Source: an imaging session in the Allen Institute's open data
# Running changes which cells are active deep in visual cortex

Fourteen minutes into this recording, a mouse that had been sitting still began to run. The screen went on showing the same flickering spots. About 0.45 mm down in its primary visual cortex, one neuron in nine had been supplying about 40% of the recorded activity. Within seconds those cells went almost silent, and their neighbours nearly tripled their output.

Running is usually said to turn up the gain of visual cortex. Here it also changed who was active. Rest favoured a minority of bright, slow cells, which may be a natural type or may be overloaded with calcium indicator. Running favoured sparse, reliable visual cells. When the screen went blank, a third small group took over.

## The circuit and the experiment

The recording covers six closely spaced planes, nominally 434 to 514 µm below the surface. This is most likely layer 5, although depth is the only evidence. Layer 5 pyramidal cells combine input from the upper layers and the thalamus and send the result to other cortical areas and to the midbrain. They come in several types, which the label used here does not distinguish.

The mouse, a five-month-old male in the Allen Institute's V1 Deep Dive project, made the calcium indicator GCaMP6s in its excitatory neurons. Each plane was imaged six times a second for an hour (one lacks the last four minutes). Many neurons showed up in several planes, and the 965 outlines amount to about 412 cells. Activity below means a cell's calcium signal above the surrounding glow, in units of its own measurement noise. An event is a clear rise in that signal, probably a burst of spikes.

The mouse had no task. It saw drifting gratings (full screen or in a small patch), flashed spots, flashed photographs, five minutes of grey, and about eight showings of a two-minute film.

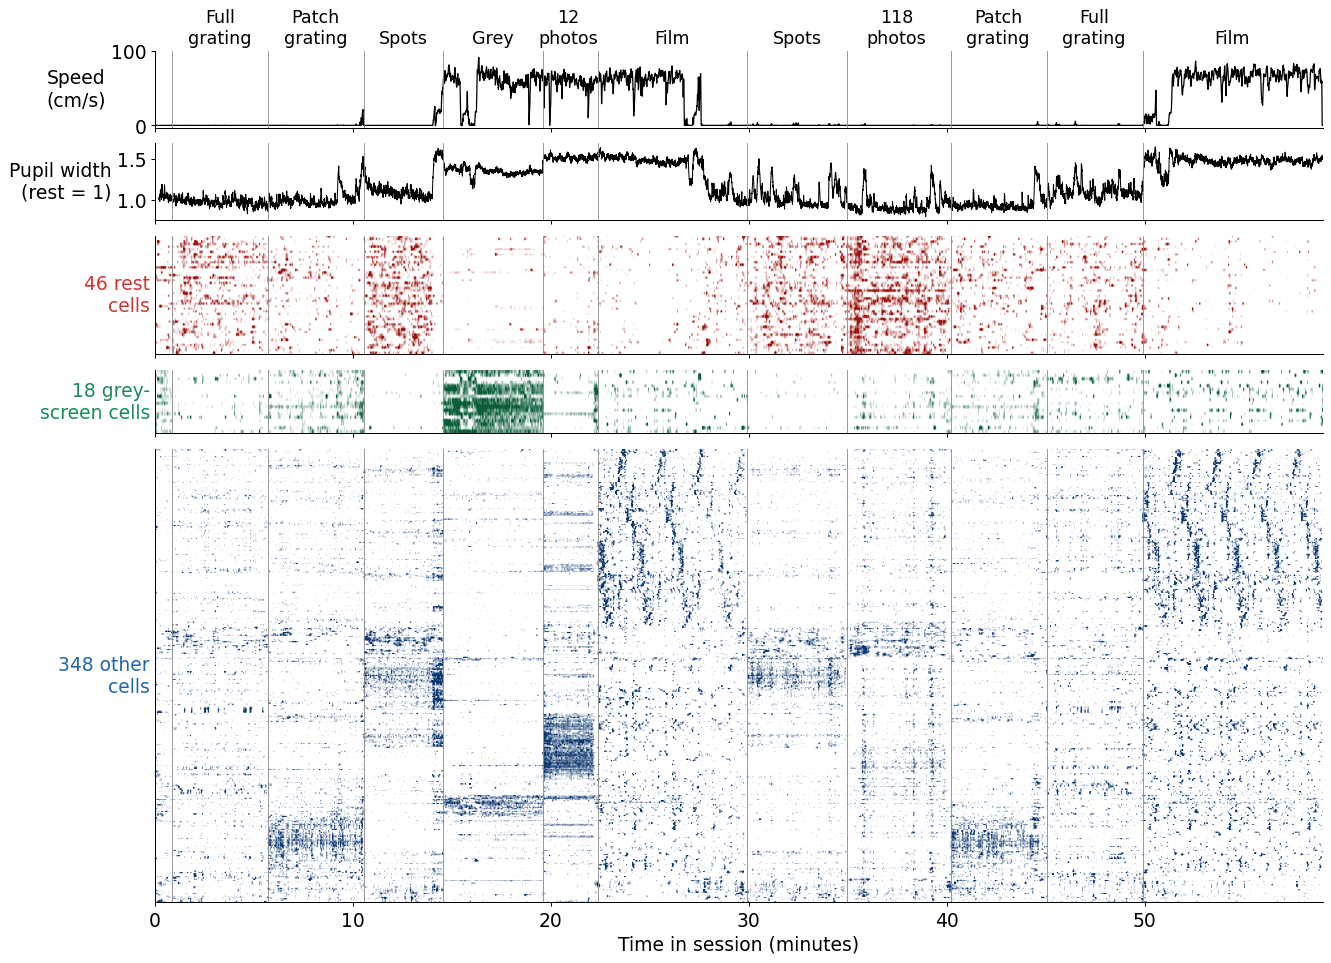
The figure shows the whole hour, one row per cell, darker when more active. The mouse ran for 36% of the time, mostly in two long bouts, at a median of 64 cm/s. Its pupil was then about 1.5 times as wide as at rest. It sat through nearly all the gratings and ran through nearly all the grey. Every second of the film was seen in both states (three minutes at rest), which makes it the fairest test of what running does.

Full-screen gratings drove tuned responses in 37% of cells, usually to both directions of one orientation, and spots revealed a receptive field in 13%. The patch drove tuned responses in 80 cells, and 50 of these lost more than half their response when the grating filled the screen. That resembles suppression by the surround. But 113 of the 153 full-screen cells showed the reverse, so the patch may have missed many receptive fields.

## 1. One cell in nine works mainly at rest

Forty-six cells (11%) were active during flashed spots and photographs at rest, and at least 2.5 times less active during such flashes while running. I call them rest cells. "Other cells" means the remaining 366, except in plots that show the grey-screen cells separately.

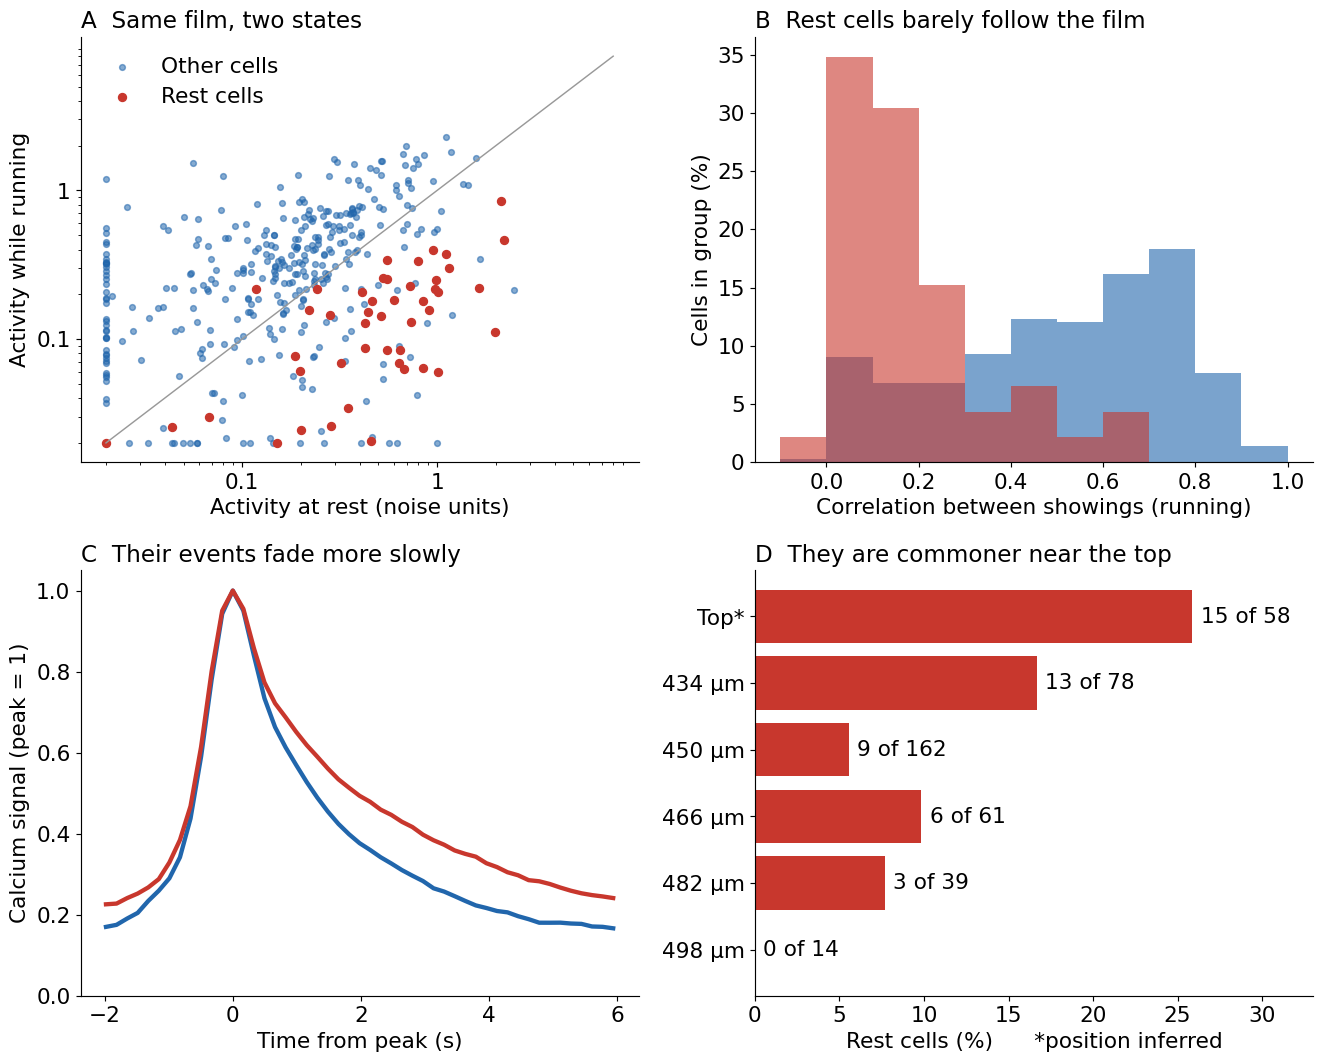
The film played no part in choosing the rest cells, yet 45 of the 46 were less active during running than at rest for the same scenes (panel A, where very low values sit along the edges). Their mean activity fell by 74%. The other cells rose by 64%, with 271 of 366 going up. A separate estimate of firing, with a higher noise floor, gave smaller changes in the same directions: down 34% and up 27%.

Rest cells made up 43% of the active cells at a typical moment during full-screen gratings, and 27% during the film at rest (about 35% and 20% if counted in events). During the film with running they made up 5%. The population average, which rose by 29% with running, hides the exchange.

Slow drift does not explain it, because rest cells were equally quiet in running bouts half an hour apart and active between them. Nor does the brain shifting out of focus. A shifted cell would brighten in one neighbouring plane as it dimmed in another. Instead, running dimmed all 34 views of these cells from higher planes and 77 of 85 views from lower ones.

Two mechanisms could produce the drop. Arousal may recruit inhibition aimed at these cells, or it may remove a kind of input that they depend on. Their link to synchronous activity (section 4) makes me favour the second.

## 2. Rest cells are slow, bright and possibly overloaded

Rest cells followed the film poorly. During running, a rest cell's response correlated from one showing to the next at a median of 0.14, against 0.55 for other cells (panel B). The pattern across 31 rest cells identified which of the film's 120 seconds was on screen 8% of the time, whereas 31 other cells managed 45%. Even at rest their responses repeated at only 0.04, against 0.20 for other cells. Gratings were different. A third of rest cells were tuned to them, and the group identified the direction of drift on 26% of trials, against 32% for as many other cells (chance is 8%).

Their events also lasted longer. For events of similar size, the signal took a median of 1.8 s to fall by half, against 1.2 s in other cells (panel C). Rest cells were concentrated near the top of the volume: 21% of cells in the two upper planes and 7% below (panel D). One of those planes is labelled as the deepest, but the cells it shares with the others place it on top. Leaving it out gives 17% against 7%.

They also looked different. The indicator normally stays out of the nucleus, so a well-focused cell appears as a ring. About half of the other cells showed a dark centre, but fewer than one rest cell in ten did. Two thirds of rest cells were among the brightest fifth of the population. Within that fifth, nearly half of the solid-looking cells were rest cells, and none of the 17 rings was.

Cells overloaded with indicator are known to be bright, filled and slow, and can respond abnormally, so overload is a serious candidate. Brightness alone is not enough to make a rest cell, since other cells of matching brightness followed the film well (0.56) and rose with running. The alternative is a distinct pyramidal type near the upper border of layer 5, although the rest cells' response to running grades into that of their neighbours. Recordings made without the indicator could decide.

## 3. The majority carry a sparse code that running doubles

Most cells were quiet most of the time. The median cell had 0.9 events a minute, and eight in ten had between 0.3 and 2.1. Event sizes had a long tail: the median was 4.6 noise units and the largest 1% exceeded 20. At any instant of the film about 5% of cells were active during running, and 3.5% at rest.

These rare events were well placed. During running, 87% of all cells followed the film better than chance, and the typical one exceeded half its peak for only 7 of the 120 seconds. One second of activity in 354 cells, compared with other running showings, identified the exact second of the film 87% of the time. Chance is below 1%. The code was stable, with showings half an hour apart agreeing nearly as well as consecutive ones (about 0.58, against 0.58 to 0.64).

At rest, reliable cells answered their favourite scene at 49% of their running strength, and identification fell to 51%. Over the same stretches of film, two resting showings agreed at 0.20 and two running showings at 0.47. Running added nothing to a cell's activity during scenes it ignored, so it acted as a multiplier. Photographs agreed, although they came in a different sequence at rest. A cell's preferred picture then drew 30% of its running response, or about half if the preference was judged at rest.

Gaze was more variable at rest, but accounts for only part of the loss. In the 61 resting seconds when it stayed within its running range, identification was still only about 60%.

Acetylcholine is a likely contributor. In other work, cholinergic axons in visual cortex signalled locomotion, and stimulating them enlarged responses in layer 5 but not in layer 2/3 (Yogesh and Keller, eLife, 2024).

## 4. At rest, large gratings set the tissue ringing at 3.8 Hz

The glow between cell bodies pools many axons and dendrites, including some out of focus. Because the six planes were scanned in turn, together they sample this glow 36 times a second, fast enough to show a rhythm.

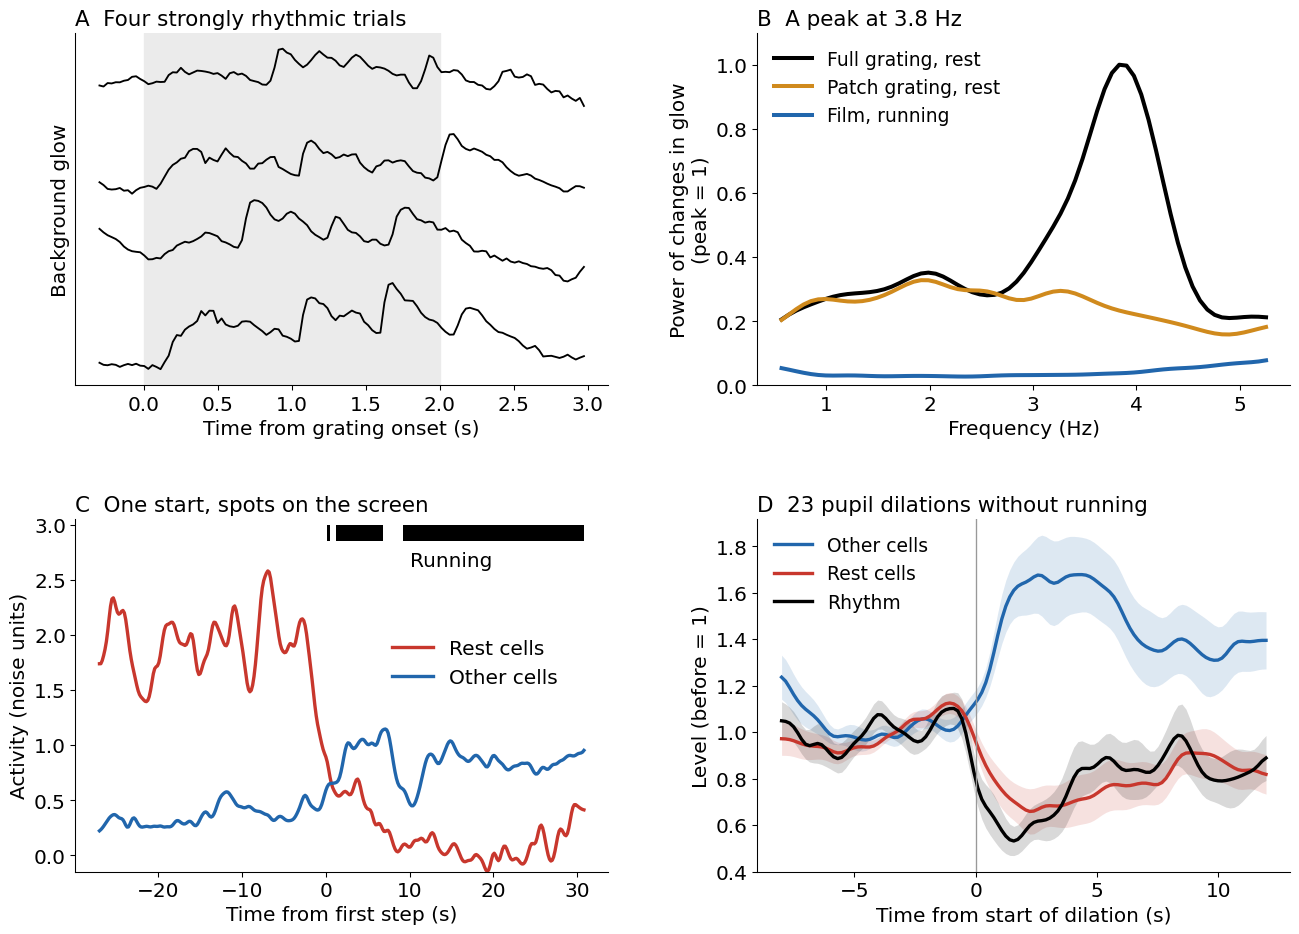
During full-screen gratings the glow often rose in a train of sharp steps (panel A), with a clear peak at 3.8 Hz (panel B). The gratings drifted at 1 Hz, and the rhythm's timing varied between repeats of the same grating, so the brain was generating it. It was twice as large during gratings as on blank trials, and larger when the pupil was small (rank correlation −0.34). The small patch raised no such peak. Neither did the film, whether the mouse ran or sat, so rest alone was not enough.

Spots and photographs happened to be flashed at 3.2 Hz, close to this frequency. At rest the glow pulsed with the spots five times more strongly than in the 25 seconds of spots seen while running. The average cell was meanwhile doing the opposite, responding far more during running. A large synchronous response in the tissue thus went with a weak response in most of its neurons.

Rest cells were the exception. In all eight stimulus blocks with long rests, they were driven harder when fluctuations at about 3 to 5 Hz were strong (correlations 0.14 to 0.57, clearly above chance in five blocks). The other cells went the opposite way in all eight (−0.08 to −0.55). Allowing for pupil size weakened the rest cells' link but did not reverse it. The link was not specific to the rhythm, however: only two blocks showed the 3.8 Hz peak, and slower fluctuations predicted rest cells about as well. Nor did rest cells fire as one body, their pairwise correlation averaging only 0.05.

Electrode recordings have described a 3–6 Hz rhythm in mouse visual cortex. It resembles the human alpha rhythm, recruits layers 4 and 5B first, and is thought to arise in the loop between thalamus and cortex, which arousal damps (Senzai and colleagues, Neuron, 2019). The rhythm here is probably the same one. I suspect that rest cells need synchronous volleys, rhythmic or not, to reach threshold, each firing on only a few of them. Some indicator-expressing mouse lines have abnormal synchronous activity (Steinmetz and colleagues, eNeuro, 2017), so its strength here may not be typical.

## 5. Arousal begins the exchange without running

At the start described in the opening, rest cells began to fall about two seconds before the first step, as the pupil began to widen (panel C). This was no general forecast of movement. Across ten starts, neither group changed consistently in the preceding second and a half.

Better evidence comes from 23 occasions when the pupil widened, by 18% on average, while the mouse at most fidgeted (panel D). Over the next few seconds the other cells rose by 64%, the 3 to 5 Hz fluctuations ("rhythm" in the plot) shrank by 28% and rest cells fell by 29%. All three changes exceeded those at random resting moments. The rest cells' fall is the least secure, because it shows only once the surrounding glow is subtracted. Their event rate went from 2.7 to 2.0 a minute, while that of other cells nearly doubled.

The exchange therefore probably starts with the neuromodulators of arousal, and does not need signals from running legs. Whether arousal alone also sharpens the code is open. At rest, a wide pupil did not improve identification of the scene (43%, against 56% with a narrow one), but gaze then strayed three times as far.

## 6. Eighteen cells keep working when the screen is blank

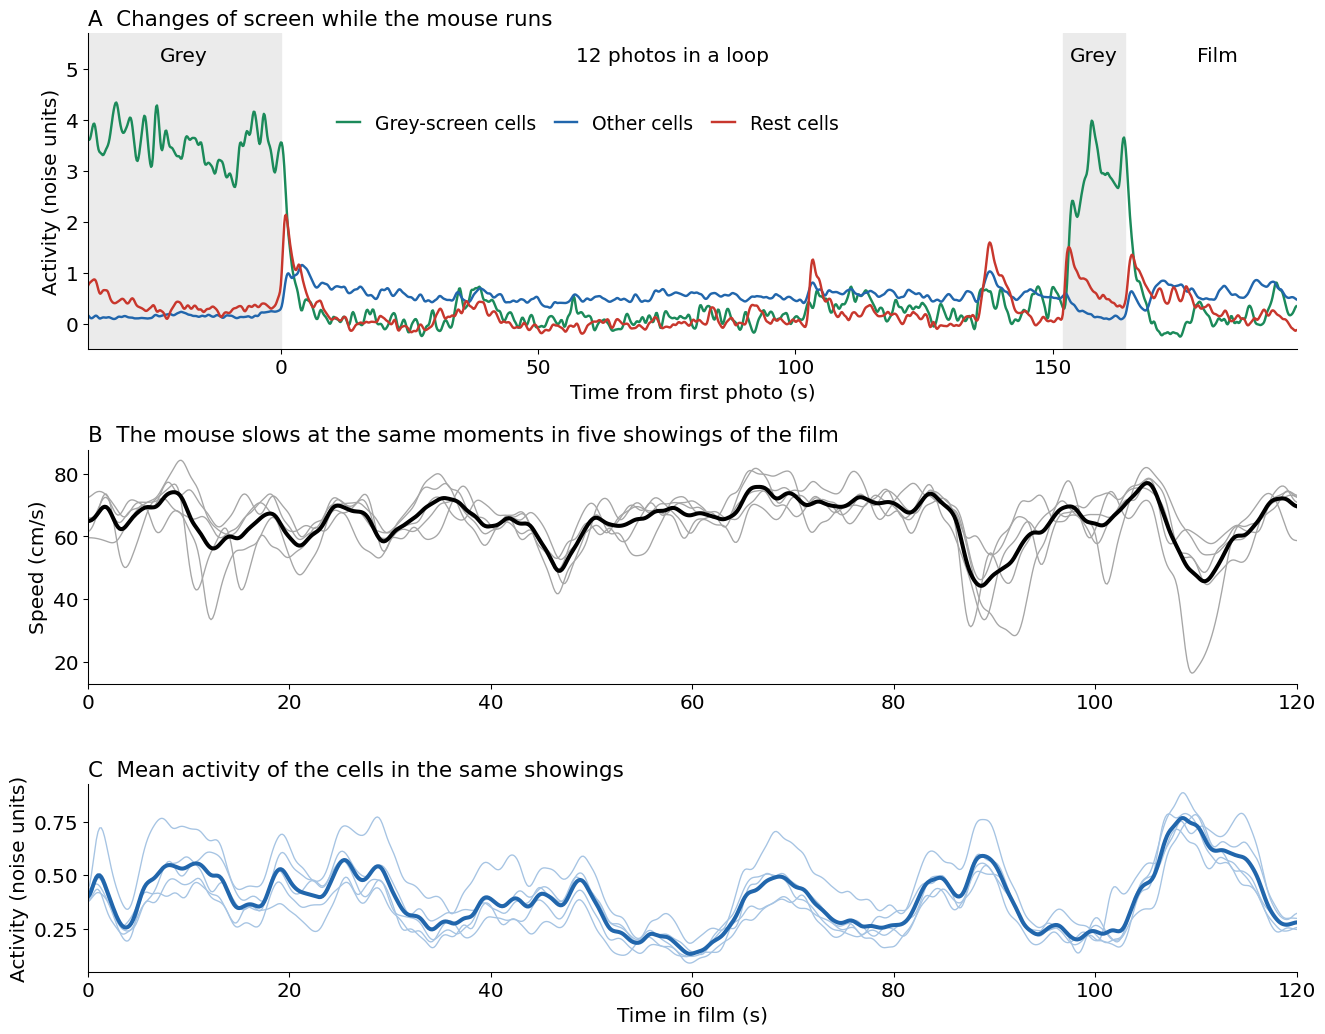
When the screen turned grey, most of the circuit shut down even though the mouse was running hard. Eighteen cells (4%), none of them rest cells, switched on and stayed on for five minutes. They were picked from the first half of that period. In the second half they supplied 58% of all activity, the median one being active 38% of the time. Of the remaining cells, 89% were active less than 1% of the time.

Photographs cut the activity of these grey-screen cells by more than 90%, and a 12-second blank brought it back (panel A). At rest, they were 3.7 times more active on blank trials than during full-screen gratings. In 17 of the 18, the cell body itself was brighter on grey than during photographs, while the surrounding glow was dimmer. Most, like rest cells, showed no dark nucleus.

Arousal mattered too. They kept about 90% of their activity through 15 seconds of pauses, when the pupil stayed wide. But on blank screens during quiet rest they reached only 30 to 40% of their running level, and supplied about a quarter of all activity.

Cells suppressed by contrast have long been known as a few percent of visual neurons. In mouse visual cortex many are inhibitory, and layer 5 pyramidal cells almost all prefer high contrast (Millman and colleagues, eLife, 2020). In this running mouse, so small a minority dominated the deep calcium activity usually called spontaneous. They probably have a steady drive that arousal raises and pattern-evoked inhibition holds down. Seventeen of them also followed the film, perhaps by firing in its emptier moments.

## 7. A new stimulus draws a brief extra response

Twelve photographs were looped 40 times during running. Cells answered their preferred picture 44% more strongly on the first loop than on the last thirty, although occasional later loops were up by about 25%. By the second loop, four seconds later, the excess had gone, and no further decline followed. The film's first showing likewise drew about 35% more activity than later running showings. Each of these is a single occasion, and surprise cannot be separated from recovered synapses.

After a one-second gap, a full-screen grating of the same orientation as the last evoked much the same response as any other. With the patch, a repeat may have cost 10 to 20%.

Abrupt changes also woke the rest cells during running (panel A). Eighteen of the 46 fired within two seconds of the first photograph, 13 when the photographs stopped, and 9 when the film began. About one did so in a typical two seconds of the loop. Running therefore leaves them able to fire, as expected if they mainly lack a sudden, shared input. They are not dependable change detectors: none fired when the spots gave way to grey, and they burst twice in mid-loop, each time just after an eye movement.

## 8. The film sets the mouse's pace

Although it had no task, the mouse slowed at the same moments of the film each time, from about 65 to about 45 cm/s at three points (panel B). Its speed correlated at 0.52 across five showings, where chance stayed below about 0.14. Eye position repeated too, at 0.84 along one axis and 0.56 along the other.

Scenes that drove the cells hardest tended to come about 2.5 s before a slowing (correlation −0.51; panel C). Yet a showing on which the cells responded more than usual was not followed by more slowing than usual. The likeliest reading is that certain scenes both excite this cortex and check the animal's stride, with no sign that these cells' overall activity sets the braking. It also means that part of a repeatable "visual" response in a running mouse may reflect its repeatable movements.

## What this adds up to

In this one mouse, the fraction of deep cells active at once stayed small, about 3 to 11% across the conditions compared, while their identity changed greatly. Rest with flashing or large stimuli favoured a bright, slow minority. Running with a rich scene favoured a sparse and precise majority. Running with a blank screen favoured a handful of persistent cells. If these groups are natural types and send their axons to different places, neither of which this recording can show, then arousal changes which parts of the brain hear from visual cortex as well as how clearly they hear.

